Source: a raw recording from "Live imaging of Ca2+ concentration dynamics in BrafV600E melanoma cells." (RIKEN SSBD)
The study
The authors ask what triggers Ca2+ transients in mouse tumour cells, used as a proxy for prostaglandin E2 secretion. They image tumours in living mice and, as here, cells in culture.

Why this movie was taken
It is one of a set of 3-minute recordings from six dishes of parental or Tbxa2r-knockout (no thromboxane A2 receptor) cells, filmed in sequence as medium and then receptor agonists were added. This is a control addition of medium to parental, serum-starved BrafV600E mouse melanoma cells expressing GCaMP6s. The moment of addition is not recorded (inferred: around the start). Wide-field, 40x, single field. Left: GCaMP6s in grey (brighter when cytosolic Ca2+ rises), fixed contrast for the dish, gamma 0.7. Right: dF/F of the same field, black (0) through red and yellow to white (1 or more); F is each pixel's 20th percentile over the movie, background included, and field-wide brightness changes were subtracted. Movement and focus shifts also appear in dF/F; a rise lasting the whole movie does not. 19 frames, about 10 s apart (4 s exposure), 0 to 180 s, so brief events may be missed or blurred. 0.568 µm per pixel, binned 5 x 5, lightly smoothed.

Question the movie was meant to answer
Does Ca2+ in parental cells change when only medium is added, and if so, in which cells and when?

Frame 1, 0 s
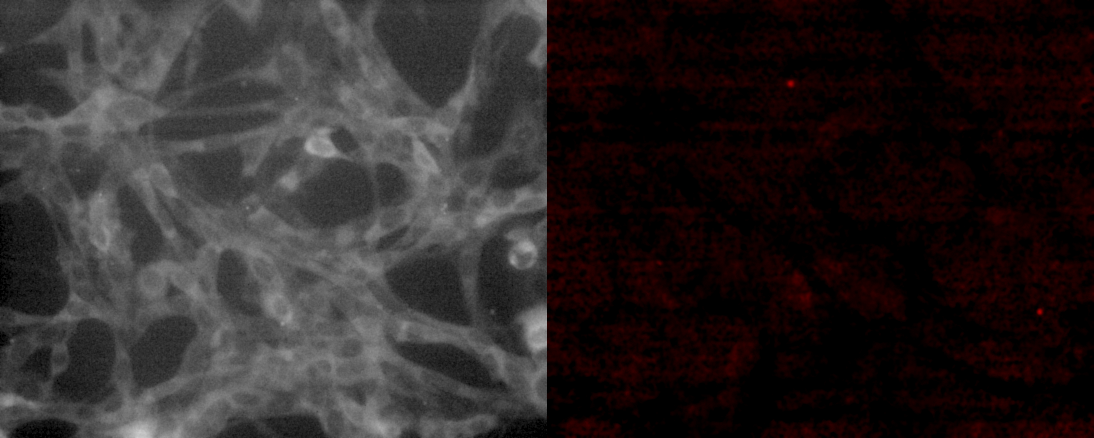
These BrafV600E melanoma cells are resting, with no clear Ca2+ transient under way. They form a branching network of long, overlapping spindle cells around cell-free gaps, and many touch, so a signal could in principle pass between neighbours. BRAF-V600E keeps the MAPK pathway active even in serum-starved cells, but cytosolic Ca2+ is controlled separately: pumps hold it low, and Gq-coupled receptors, such as the thromboxane A2 receptor these parental cells retain, typically raise it through PLC and IP3-driven release from the ER, followed by store-operated entry. Ca2+ also activates cytosolic phospholipase A2, which frees arachidonic acid for prostaglandin synthesis; in kidney epithelial cells, Ca2+ transients trigger PGE2 discharge and ERK activity promotes it [PMC10945702], hence the use of Ca2+ as a proxy for PGE2 secretion.

Adding medium tests whether flow, dilution or mixing alone can trigger Ca2+ release, for example through ATP, which many cultured cells release during medium changes [PMC5610203].

GCaMP6s is dim to moderate in most cells, and dF/F is near zero apart from a faint patch over central cells, too weak to call a response. A few compact or rounded cells are brighter, including one beside a central gap and others at the edge of the field; they may be thicker, express more sensor, or have chronically high Ca2+, which dF/F would not show. One, a sphere about 16 µm across with a bright, clumped rim, sits in the right-hand gap and is probably detaching or dying.

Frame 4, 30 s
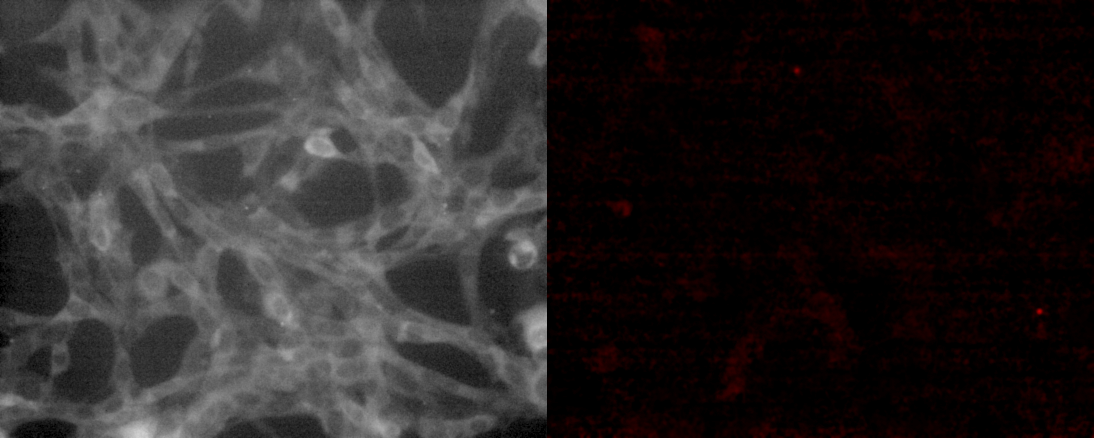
The culture stays near resting Ca2+, with brief rises in one or two single cells and no coordinated response to medium. The clearest is in a cell bordering the large gap at the left of the network: relative to the rest of the field its GCaMP6s is about 15% brighter at 10 and 20 s than at 0 s, and its dF/F has halved by 30 s. A weaker patch in the right-hand network is visible at 10 s, smaller at 20 s and nearly gone at 30 s. The faint signal in an upper-left cell at 30 s is barely above the scatter between cells, and a patch among the lower central cells changes by only a few per cent after 0 s, so neither is a convincing rise.

Cells touching the left-hand cell show no following rise, so there is no sign of a spreading ATP or gap-junction wave. Such brief, isolated rises probably reflect small spontaneous ER Ca2+ release quickly cleared by pumps: in other parental dishes recorded before any addition, single cells also rise on their own. Widespread flow-triggered release would have brightened many cells' GCaMP6s; none is evident, although the time of addition is uncertain.

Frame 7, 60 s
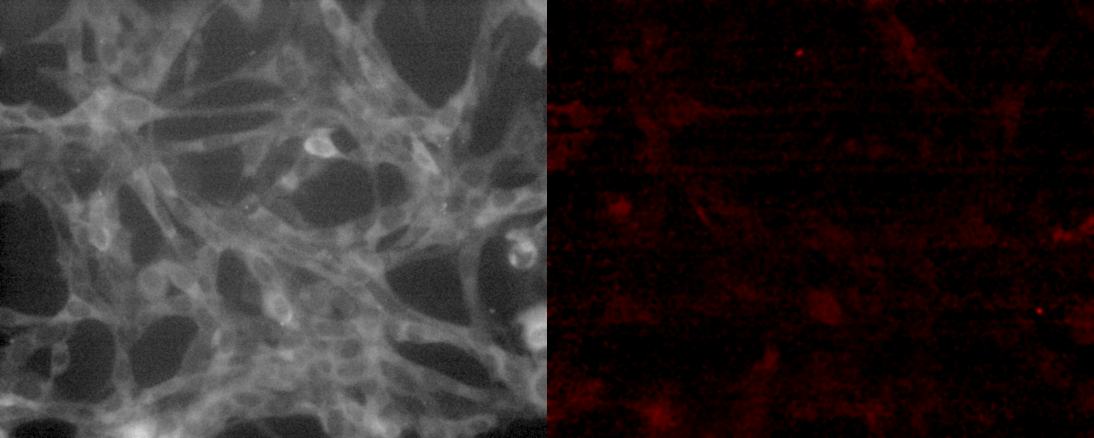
A few more cells show small Ca2+ rises after a quiet moment at 40 s, still scattered and weak; part of that quiet is a brief 3-4% dimming of the whole field. The sharpest rise is in a process at the right edge, which brightens by about 15% between 40 and 50 s and stays up at 60 s. The cell beside the left-hand gap, low at 40 s, rises by about 10% at 50 s, and a spindle cell at the top begins to brighten. At 60 s a cell below the lower-left gaps jumps by about 12%, a compact lower central cell by about 9%, and the large upper-left cell and the arm beside it are also raised. All remain at the low end of the scale.

This is the left-hand cell's second rise. Repetition would suit spontaneous ER release and refilling, probably at low IP3, better than a single response to medium, though two weak events are not a rhythm. The rises appear in separated cells without an advancing front, which argues against a spreading ATP or gap-junction wave. In a parental dish recorded before any addition, single cells rise far more strongly than this, so nothing here exceeds spontaneous activity. A delayed, weak effect of medium remains possible, and a slight focus shift could explain the faintest signals outlining cell processes.

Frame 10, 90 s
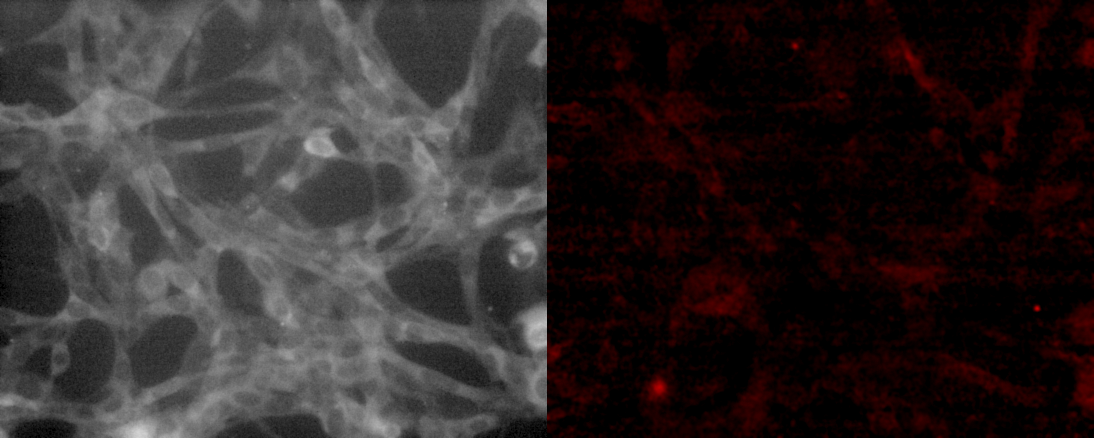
The cells still show only weak, scattered Ca2+ rises, though a little more of the network takes part. The lower central cell and the cell beside the left-hand gap settle by 70-80 s, and the process at the right edge declines slowly, as pumps would clear it. A group of compact cells between the lower-left gaps starts to rise at 80 s and is clearer at 90 s. The upper spindle cell stays up and strengthens, while the part of the bundle beside it, raised by about 10% at 60-70 s, is back to its starting level at 90 s. A long process bordering the upper-right gap brightens gradually. Turnover among separated cells suits independent, small ER releases cleared by pumps; no front links them. The slow rise along thin processes may instead be a slight focus or shape change, and a weak, delayed effect of medium is not excluded.

The brightest dF/F spot, at lower left, marks cell movement more than Ca2+. On the strand between the two lower-left gaps a cell pushes a broad protrusion or bleb into the gap, its edge advancing about 3 µm between 60 and 90 s, so GCaMP6s-filled cytoplasm now covers ground that was dark. It starts within about 10 s of the brief rise in the cell just below it at 60 s; a local Ca2+ rise can drive actomyosin contraction and blebbing, but one coincidence does not show that it did so here.

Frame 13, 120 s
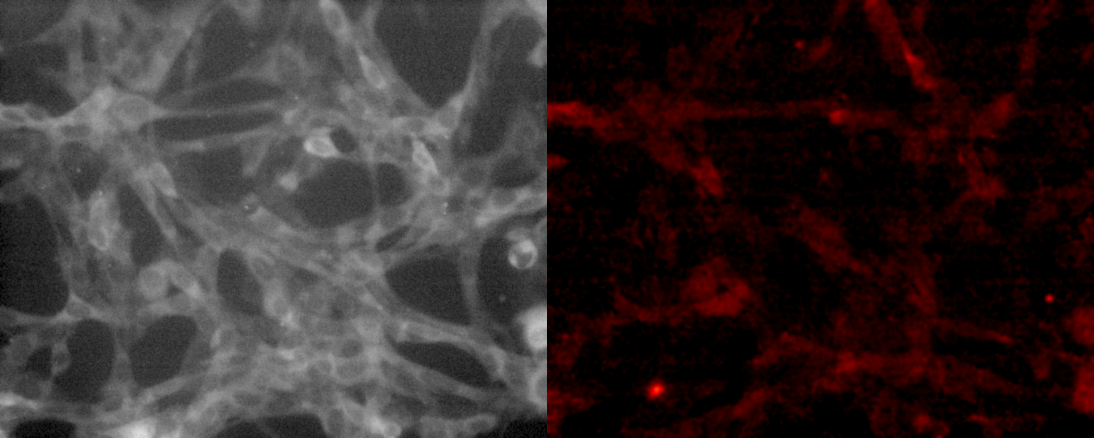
Most of the field brightens slowly together, but little of this can be read as a shared Ca2+ rise: by 120 s the cell-free gaps have brightened by roughly the same proportion as the cells, about 15%. Out-of-focus light from the cells could contribute to the gaps, yet illumination or focus drift is at least as likely. Against that background a minority of cells stand out. The compact cells between the lower-left gaps have stayed up since 80 s, longer than the earlier brief rises; the upper spindle cell is about 20% up; the upper-left arm, raised since 60 s, strengthens; and from 110 s the lower central network and the diagonal central cells join in.

Other cells go the opposite way. The left-hand gap cell and two lower central cells, active or bright earlier, are now 10-20% dimmer relative to the field, which dF/F cannot show because it is black below baseline. A right-central patch also subsides. Separate regions rising and falling, with no resolvable front, make a cell-to-cell wave unlikely and fit cells balancing ER release, entry and pumping individually, with local shape or focus change mixed in. A late effect of medium is possible but not needed. The protrusion on the lower-left strand keeps advancing into its gap. No cell shows a strong, agonist-like transient.

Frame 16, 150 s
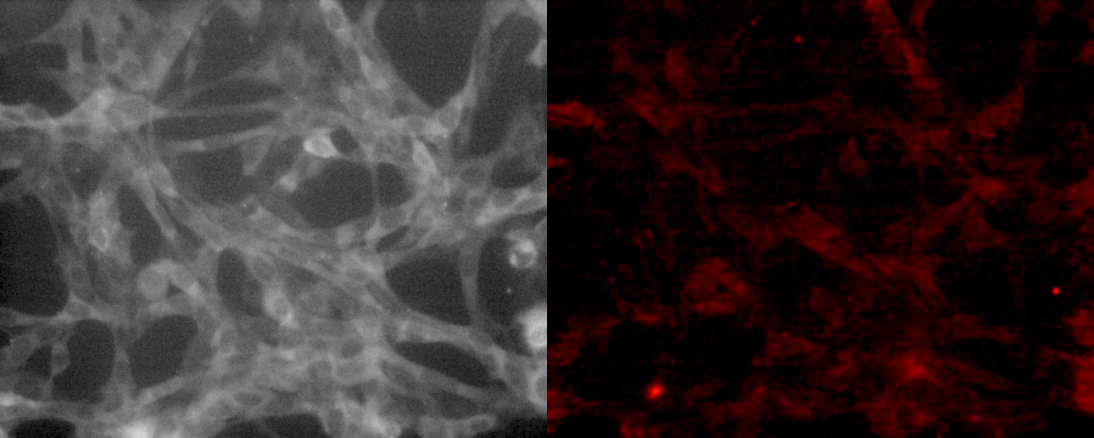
The cells keep weak, low-amplitude changes in parts of the network, and the regions now diverge. The apparent halt in the shared rise is largely not cellular: at 140 s the whole field, cells and cell-free gaps alike, dims by about 7% and recovers by 150 s, faster and more uniformly than separate cells would clear Ca2+. Corrected for that, the diagonal central cells strengthen by 130-140 s and stay up, the compact cells between the lower-left gaps remain raised but past their strongest, and the upper-left arms and the upper spindle cell decline.

If uniform IP3 production were raising Ca2+ everywhere, these regions should move together. Cells probably balance leak or ER release and store-operated entry against pumps individually, though local movement or uneven focus could contribute; by 150 s fine detail is softer, so focus is shifting.

In the lower central network one patch fades after 120-130 s while another, about 40 µm away, begins at 120 s and is strongest at 150 s. Local ATP or gap-junction relay is possible, but a single pair with no onward spread is equally consistent with independent timing. The protrusion on the lower-left strand has stopped about 6 µm into its gap and holds there, so it is not a quickly retracting bleb. No strong, network-wide transient follows medium.

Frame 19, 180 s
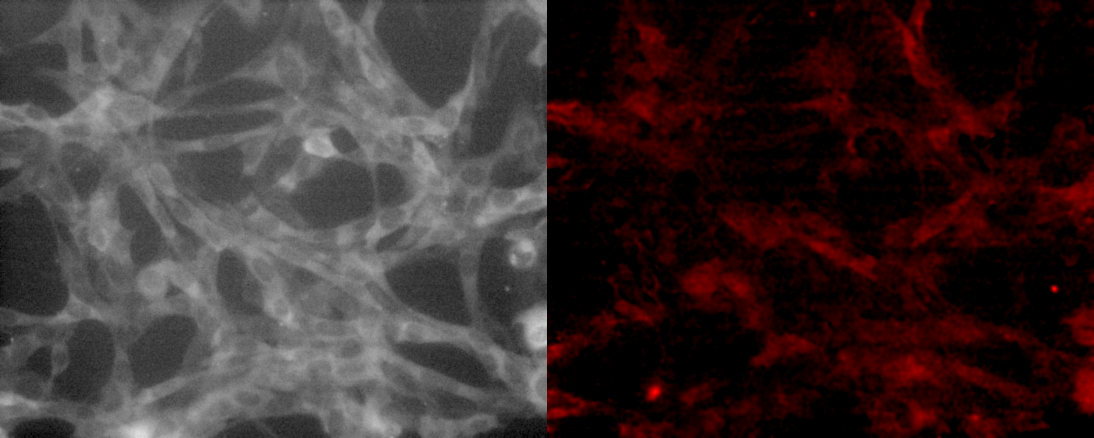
One thin cell in the upper bundle, beside the spindle cell, gives the sharpest Ca2+-like rise of the recording: its GCaMP6s brightens by more than 20% between 160 and 170 s and is still about 18% up at 180 s. Its outline fills without moving, and no neighbour visibly follows, so a spontaneous release confined to one cell is the simplest reading. A group of upper-left cells also brightens at 180 s, by about 13%, while the nearby arm that faded earlier stays down. The diagonal central cells, the lower-left compact cells and the lower central patch stay up, and the band right of the central gap, the cells at the right edge and long processes at lower right strengthen.

The broader rise is probably mostly optical. Cell-free gaps are now about 30% above their starting brightness and the cells about 24%, fine contrast has fallen since 150 s, and the dF/F increasingly follows cell margins. Slow IP3-driven leak with store-operated entry could still contribute in individual cells. The small hollow inside the compact cells' dF/F is a cell-free space between them.

Over three minutes, parental cells show scattered low-amplitude rises and falls and a late, ambiguous drift, but no strong or synchronous transient. In kidney epithelial cells PGE2 discharge needed a Ca2+ transient above a threshold [PMC10945702]; the sensors differ, but rises this small give no reason to infer a burst of secretion. Without a pre-addition baseline for this dish, a small medium effect remains possible, and brief events between frames could be missed.

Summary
These BrafV600E melanoma cells hold cytosolic Ca2+ low with pumps, while small ER releases and store-operated entry probably push it up briefly; GCaMP6s reports the balance. At 0 s the touching, spindle-shaped cells are near rest. From 10 to 60 s, weak rises come and go in scattered cells: the cell beside the left-hand gap rises twice (10-20 s and 50-60 s) and a process at the right edge once, sharply, at 50 s. Between 80 and 100 s, compact cells between the lower-left gaps rise and an upper spindle cell strengthens, and both stay up longer. From 110 s central and lower cells join, while the left-hand cell and some lower central cells dim by 10-20% relative to the field. At 170 s a thin cell in the upper bundle brightens by more than 20%, the sharpest step of the recording. No front passes from cell to cell, so an ATP or gap-junction wave is not supported. Much of the late, shared rise is probably focus or illumination: cell-free gaps brighten as much as cells, the whole field dips together at 40, 140 and 170 s, and detail softens from 150 s. The intense lower-left spot is a cell protrusion that advances about 6 µm into a gap between 60 and 130 s, not a Ca2+ transient.

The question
Largely answered for strong responses: parental cells show no strong or synchronous Ca2+ transient in any sampled frame. Small changes, mostly 10-25%, occur in the left-hand gap cell (10-20 and 50-60 s), the right-edge process (from 50 s), a lower-left cell (60 s), the upper spindle cell (from 50 s), the lower-left compact cells (from 80 s), parts of the central and lower network (110-180 s) and a thin upper cell (170-180 s). None can be attributed to medium: the addition time is unknown and this dish has no identified baseline. Two other parental dishes were filmed before any addition, and single cells there rise spontaneously, in one dish to dF/F near 0.7 and within 20 s of a neighbour; activity here is no greater. Sampling every 10 s could miss brief transients, a field-wide rise could be partly subtracted, and dF/F hides falls.

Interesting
1. Two cells or small groups rise twice: the one beside the left-hand gap, about 40 s apart, and part of the upper bundle, weakly at 60-70 s and strongly at 170 s. This could be spontaneous ER release and refilling. Confidence is low to moderate: pairs of events do not establish a rhythm. Image faster and longer without addition, then block Gq or deplete stores with thapsigargin.

2. A cell on the lower-left strand protrudes into the gap within about 10 s of a one-frame rise in the cell just below. Ca2+-driven contraction could push out cytoplasm, or the two may be unrelated. The protrusion is clear; the link is a guess from one event. Image a membrane marker with the Ca2+ sensor and ask whether buffering Ca2+ with BAPTA-AM stops such protrusions.

3. A few compact or rounded cells keep high GCaMP6s brightness throughout. The one beside the central gap may be thick or express more sensor; the sphere with a clumped rim in the right-hand gap was probably dying or loosely attached, as it is missing when the same field is filmed again four minutes later. Test with ratiometric or lifetime Ca2+ imaging and a viability dye.

